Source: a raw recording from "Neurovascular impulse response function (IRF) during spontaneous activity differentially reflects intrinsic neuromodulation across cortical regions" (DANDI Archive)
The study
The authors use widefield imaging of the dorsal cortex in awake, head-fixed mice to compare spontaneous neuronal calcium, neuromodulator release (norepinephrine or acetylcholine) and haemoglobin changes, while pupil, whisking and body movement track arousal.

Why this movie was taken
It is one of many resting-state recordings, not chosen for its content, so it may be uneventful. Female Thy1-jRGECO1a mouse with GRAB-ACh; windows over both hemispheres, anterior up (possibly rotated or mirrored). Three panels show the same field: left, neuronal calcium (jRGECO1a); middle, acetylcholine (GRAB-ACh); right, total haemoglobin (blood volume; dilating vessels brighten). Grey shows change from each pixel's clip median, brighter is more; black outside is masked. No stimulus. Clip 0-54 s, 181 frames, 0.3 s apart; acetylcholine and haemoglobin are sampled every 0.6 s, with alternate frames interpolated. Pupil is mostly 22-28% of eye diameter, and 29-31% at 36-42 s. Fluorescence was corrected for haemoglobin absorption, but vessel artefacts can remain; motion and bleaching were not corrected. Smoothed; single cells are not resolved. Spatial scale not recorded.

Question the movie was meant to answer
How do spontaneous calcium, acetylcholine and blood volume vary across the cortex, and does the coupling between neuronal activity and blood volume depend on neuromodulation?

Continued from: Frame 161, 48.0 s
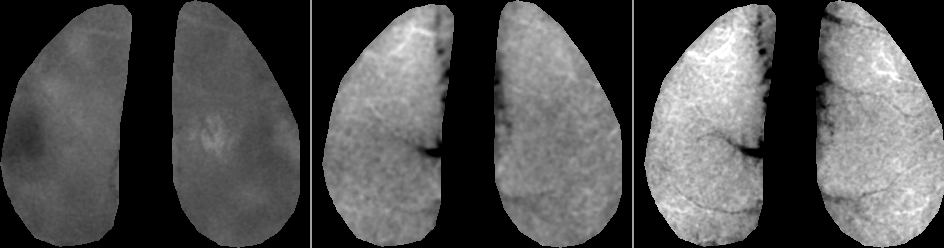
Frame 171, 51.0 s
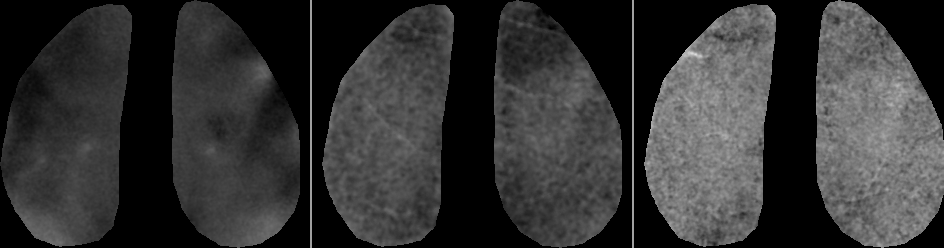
Limb sensorimotor cortex fires repeatedly, then falls silent; body movement over 48-50 s is nearly three times its recording median (13.5 against 5.1 mV). The weak activity at 48.0 s becomes a strong, sharply bounded burst at 48.3 s, with a weaker counterpart in the other hemisphere and raised posterior calcium. It fades through 48.9 s, fires again at 49.2 s, disappears by 49.5 s, and recurs weakly and one-sidedly at 50.1-50.4 s as posterior cortex falls low, most deeply in the opposite hemisphere. By 51.0 s a small trough lies within the former active area and a deeper one lateral to it, probably through lost excitatory drive or recruited inhibition.

GRAB-ACh rises frontally with the first two firings, peaking around 49.2 s as blood volume falls, but not with the last. It then declines, deepest in medial frontal cortex by 51.0 s. Blood volume changes little after 50.1 s, so falling acetylcholine is plausible.

Blood volume drops from its 48.0 s level to a low at 49.2 s, then evens out, without distinct branch dilation over the burst. The midline defects vanish by 48.6 s, return at 49.2 s and clear again, and vessels reverse contrast repeatedly, so my venous-squeezing idea now looks less likely than movement-related artefact.

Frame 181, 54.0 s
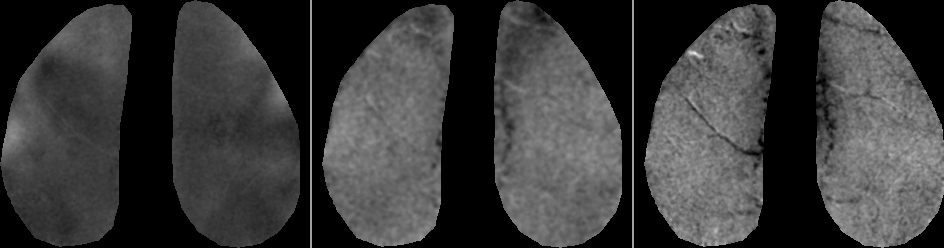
Limb sensorimotor cortex fires a brief bilateral burst, and a diffuse blood-volume rise follows. Posterior cortex falls low at 51.6 s, mainly in one hemisphere, then both limb areas and the surrounding cortex brighten in calcium at 51.9 s. The burst has nearly gone by 52.5 s. In one hemisphere lateral activity then shifts posteriorly beside a trough, before small lateral foci appear on both sides by 54.0 s.

Tissue blood volume is low at 52.2 s, peaks near 52.8 s, roughly a second after the burst, a plausible neurovascular delay. However, the bright branches are mainly frontal and posterior, so global relaxation or displacement is likelier than local dilation. Volume is falling by 53.4 s. Midline margins are dark from 51.9 s, ease at 52.8 s and darken again by 54.0 s, following the global swing at a lower level, so a shift of the brain or venous emptying is possible.

GRAB-ACh rises broadly to 52.8 s and stays partly raised as blood volume falls. Some acetylcholine release is plausible, but its vessels and frontal decline still copy haemoglobin.

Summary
Cortical neurons, cholinergic axons and blood vessels vary here on different scales. Pyramidal populations switch within 0.3-0.6 s between focal bursts and regional low-calcium states, often in similar areas of both hemispheres. Probable limb sensorimotor cortex fires strongly near 3.0, 10.5, 21.0, 32.4, 35.7-38.4 and 48.3 s, and more weakly near 8.7, 18.9, 31.5, 34.5 and 49.2 s, while lateral populations, probably whisker or face cortex, flicker between bursts. Body movement tends to be higher when limb cortex is more active. Mean GRAB-ACh rises and falls with mean cortical calcium (correlation about 0.7 with no lag), not just through blood volume, so cholinergic axons probably release acetylcholine broadly, with a frontal weighting, around movement-like bursts. The best-supported release is at 36-37 s, when the pupil is largest.

Blood volume mostly swings across both hemispheres together: it is low near 4.2 s, high near 6.0 s, and refills around 14-15, 18, 23-27 and 47-48 s. Arousal-linked changes in arteriolar tone probably contribute, with movement and breathing superimposed. Several falls precede limb bursts, so those bursts cannot trigger them. Only the long burst at 36 s clearly recruits local dilation, visible by 36.6 s and peaking near 37.8 s at 1.0-1.5 uM above the surrounding cortex.

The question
The movie answers the first part partly and the second not at all. Calcium varies as fast, regional events (18.3, 36.0 s), whereas blood volume varies mainly as slower, widespread swings (6.0, 18.3 s) that often lack matching calcium. GRAB-ACh is smooth and widespread. Its link to calcium is equally strong in three other recordings from two mice, including this one, but it shares vessels and midline defects with haemoglobin (36.0, 54.0 s), so the size and timing of single events are uncertain.

Local coupling is clearest at 36.0-37.8 s: dilation follows the bilateral burst by about a second, while the pupil is large and GRAB-ACh is high. After the other limb bursts, blood volume over limb cortex in one hemisphere rises on average by only about 0.15 uM, and not measurably in the other. The 36 s event also has the most prolonged firing and above-median movement, so neuromodulation cannot be separated from activity strength or duration. Norepinephrine is not measured.

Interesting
1. Anterolateral or lateral neurons beside limb cortex fall into deep low-calcium states before or after bursts (9.6, 12.0, 20.4, 51.0 s). This could be surround inhibition or lost thalamic drive. I am confident of the troughs and unsure of the cause. Imaging interneurons, or silencing them during bursts, would test it.

2. Global blood volume tends to fall about 1.8 s after GRAB-ACh and calcium rise, which would fit arousal-linked constriction. The swing has a period near 4 s, so cause and phase are hard to tell apart, and the relation is weak or absent in two of three comparison recordings. Confidence is low; measuring norepinephrine and breathing together with vessel diameter would test it.

3. Lateral tissue and fine branches sometimes lose blood before midline vessels (19-21, 33.9 s), and refilling is not always in that order: midline margins fill first at 21.6 s. Arteriolar tone and venous pressure may act separately. Confidence is low because displacement contributes; two-photon vessel diameters with motion correction and breathing records would test it.

